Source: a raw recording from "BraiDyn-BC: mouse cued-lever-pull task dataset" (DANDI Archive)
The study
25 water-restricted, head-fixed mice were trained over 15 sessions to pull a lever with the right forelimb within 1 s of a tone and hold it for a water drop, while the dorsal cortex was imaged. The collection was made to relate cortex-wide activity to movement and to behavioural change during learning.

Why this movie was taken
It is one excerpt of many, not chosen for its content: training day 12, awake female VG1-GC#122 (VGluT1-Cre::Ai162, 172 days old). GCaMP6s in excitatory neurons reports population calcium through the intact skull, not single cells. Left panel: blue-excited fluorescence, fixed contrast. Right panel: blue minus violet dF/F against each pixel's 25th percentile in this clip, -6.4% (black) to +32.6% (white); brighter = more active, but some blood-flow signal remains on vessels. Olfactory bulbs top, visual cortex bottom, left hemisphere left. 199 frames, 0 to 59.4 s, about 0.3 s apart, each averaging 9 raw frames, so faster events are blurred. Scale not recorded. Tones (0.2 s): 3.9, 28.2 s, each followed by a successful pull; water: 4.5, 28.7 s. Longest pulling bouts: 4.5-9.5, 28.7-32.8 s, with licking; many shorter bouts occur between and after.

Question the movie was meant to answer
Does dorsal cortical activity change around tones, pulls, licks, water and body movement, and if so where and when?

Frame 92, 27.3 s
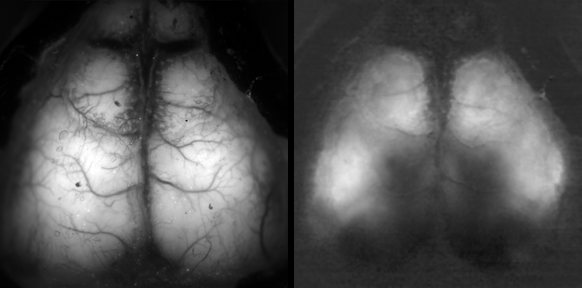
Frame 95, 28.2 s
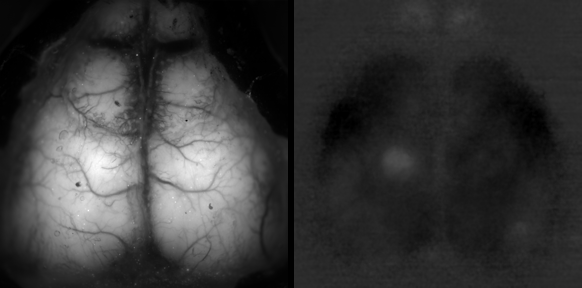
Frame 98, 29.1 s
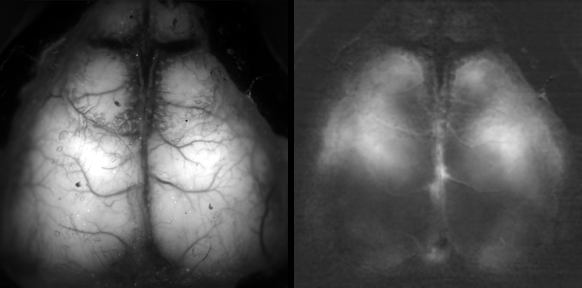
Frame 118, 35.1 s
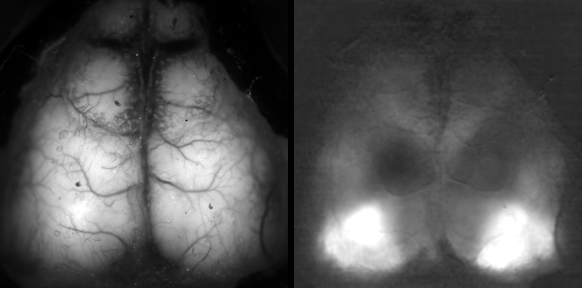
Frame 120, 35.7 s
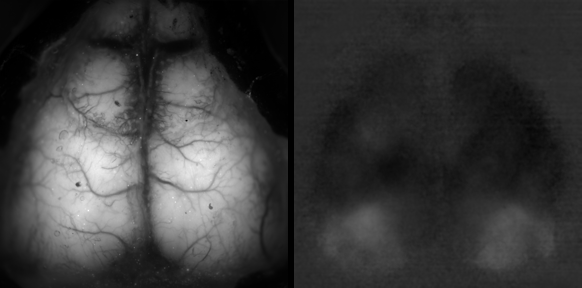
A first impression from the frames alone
Strong cortical events without a pull fall about when the next self-paced pull would be due. By the behaviour times in the notes, uncued pulls often recur every 1.5-3 s (for example 35, 37, 38.6, 41.2, 43.8, 46.0, 48.7, 51.7 s) and lengthen late in the clip. The strong event at 27.3 s had no pull within a second and came 2.9 s after the 24.4 s pull onset. The 57.6-57.9 s event came about 2.3 s after the 55.5 s onset. The 27.3 s frame closely resembles 37.2 s, when a pull was made. A slow internal rhythm may therefore drive cortical launch events whose motor output is sometimes withheld or stays below the lever threshold. The pacing and the aborted-action reading are inferences. Two events are few, and pulls are frequent enough for chance alignment.

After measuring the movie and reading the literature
Cortical bursts without pulls follow no clear rhythm
Twice in a minute a mouse's cortex lit up sharply, as it more often does around a lever pull, although no pull was recorded; the timing of such bursts shows no clear rhythm, and whether a small unrecorded movement caused them could not be tested.

Not tested, first: without video, raw lever position or the full session, no movement could be seen or excluded at either event, and the pacing test came out against the first reader.

Two strong cortical events without a recorded pull are real. At 27.3 s frontal and lateral cortex rose to about +20 and +24% while visual cortex stayed flat. At 57.9 s nearly all dorsal cortex brightened. Raw blue brightness rises at the same places with no measured shift. The first map resembles a pull at 37.2 s (r=0.89); the second does not resemble the first (r=0.20).

Sharp bursts are pull-linked in this mouse: 9 of 11 one-frame rises >=12% fall within 0.45 s of a pull onset, against 3.2 expected (threshold chosen afterwards). The exceptions are the two events. None of the five other movies has an equally sharp no-pull burst; two of four other task movies have weaker ones. This favours a relation to action and counts against calling the events unrelated background.

A slow rhythm is not supported. The two events lie close to the median pull interval (P about 0.05, post hoc), but pooled no-pull peaks do not (P=0.87, 0.57 and 0.66), 0 of 5 task movies has a significant pull period, and 63% of pull-free time is already 1.5-3 s after a pull. Pooled peaks precede the next pull slightly more closely than expected (P=0.056), which is suggestive and biased by the guard. Ten peaks cannot exclude a weak tendency.

The cause is inferred. A small unscored movement is most likely (about 50%): large resting bursts coincide with high load (four of four largest), and the lever counts only pulls beyond 1 mm. Against this, no-pull peaks in the task sit in low-load bins (8 of 8 without a pull in the bin), load in the main movie tends the opposite way, and six of ten resting peaks have low load. The sensor also misses genuine pulls. An internal state change (25%) or an unexecuted launch (13%) remains possible.

Processing: averaging nine frames (0.3 s) blurs onset and width, so lead before pulls and interictal-like width cannot be judged. The clip-based 25th percentile sets the apparent troughs and percentages but cannot create an abrupt rise also seen in raw blue. Violet subtraction leaves vessel signal, not these broad patterns. The one-minute excerpt is the main limit on timing.

Nearest opened work, PMC9671502, covers slow activity before self-initiated pulls and isolated limb movements; what is left is two brief bursts in one clip.

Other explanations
(1) Internal state change without movement, about 25%. For: whole cortex at about -3 to -4% for 1 s before 27.3 s; low load. Against: no deep trough before 57.9 s; troughs depend on the clip baseline; sharp bursts are pull-linked.
(2) Pull-like launch without execution and without a clock, about 13%. For: 9 of 11 sharp bursts at pulls; 27.3 s map r=0.89 with a pull. Against: 57.9 s map r=0.20 with 27.3 s; no lever trace. Late limb-area signal (1.9 and -3.9%) does not decide, because some real pulls gave -3.1 and -5.1.
(3) The reader's slow pacing rhythm, about 7%. For: n=2 P about 0.05; 57% of main-movie lateral power at 0.3-0.6 Hz, although pulls contribute; next pull for ten pooled no-pull peaks comes somewhat early (median 1.35 versus 1.85 s, P=0.056). Against: all pooled timing tests, no pull period, and a pull only 1.2 s after 57.9 s.
(4) Aberrant GCaMP events, about 4%. For: large, brief. Against: authors report none, 9 of 11 pull-linked. 0.3 s averaging prevents a width test.
(5) Blood flow, motion or display, <2%.

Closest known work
Nearest opened: PMC9671502 (passages): widefield calcium in mice making self-initiated lever pulls; pulls favour phases of slow activity, and isolated limb movements unrelated to pulls also have cortical activation. Same: widefield, uncued pulls, activity around non-pull movements. Differs: slow multi-second signals. Left as new: only two sub-second bursts without a pull in one clip; no rhythm.
PMC13326863 (opened, passages): spontaneous whisking with body twitches; auditory cortex, mainly two-photon.
PMC10860602 (opened, passages): whisking changes barrel cortex; cellular, no lever.
PMC5604087 (opened, passages): interictal-like events in some GCaMP6 lines; I found no Ai162 entry.
PMC5196025 (not opened): whisker motor cortex initiation signals.
PMC12307678 (opened, passages): source.

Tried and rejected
Timing against pull-free time at three thresholds: null pooled. Pull period by shuffled intervals: null in 5 of 5 task movies. Inserting events in the pull train: null. Next-pull latency: P=0.056, biased by the 0.9 s guard. Late limb-area signal: undecided. Load with versus without peaks: no movie of 6 significant by Mann-Whitney (P 0.067-0.754; main tends to lower load with peaks, P=0.075). My earlier statement that ordinary movement is a sufficient explanation was narrowed: load does not show it. ROIs were hand-placed, not atlas-based.

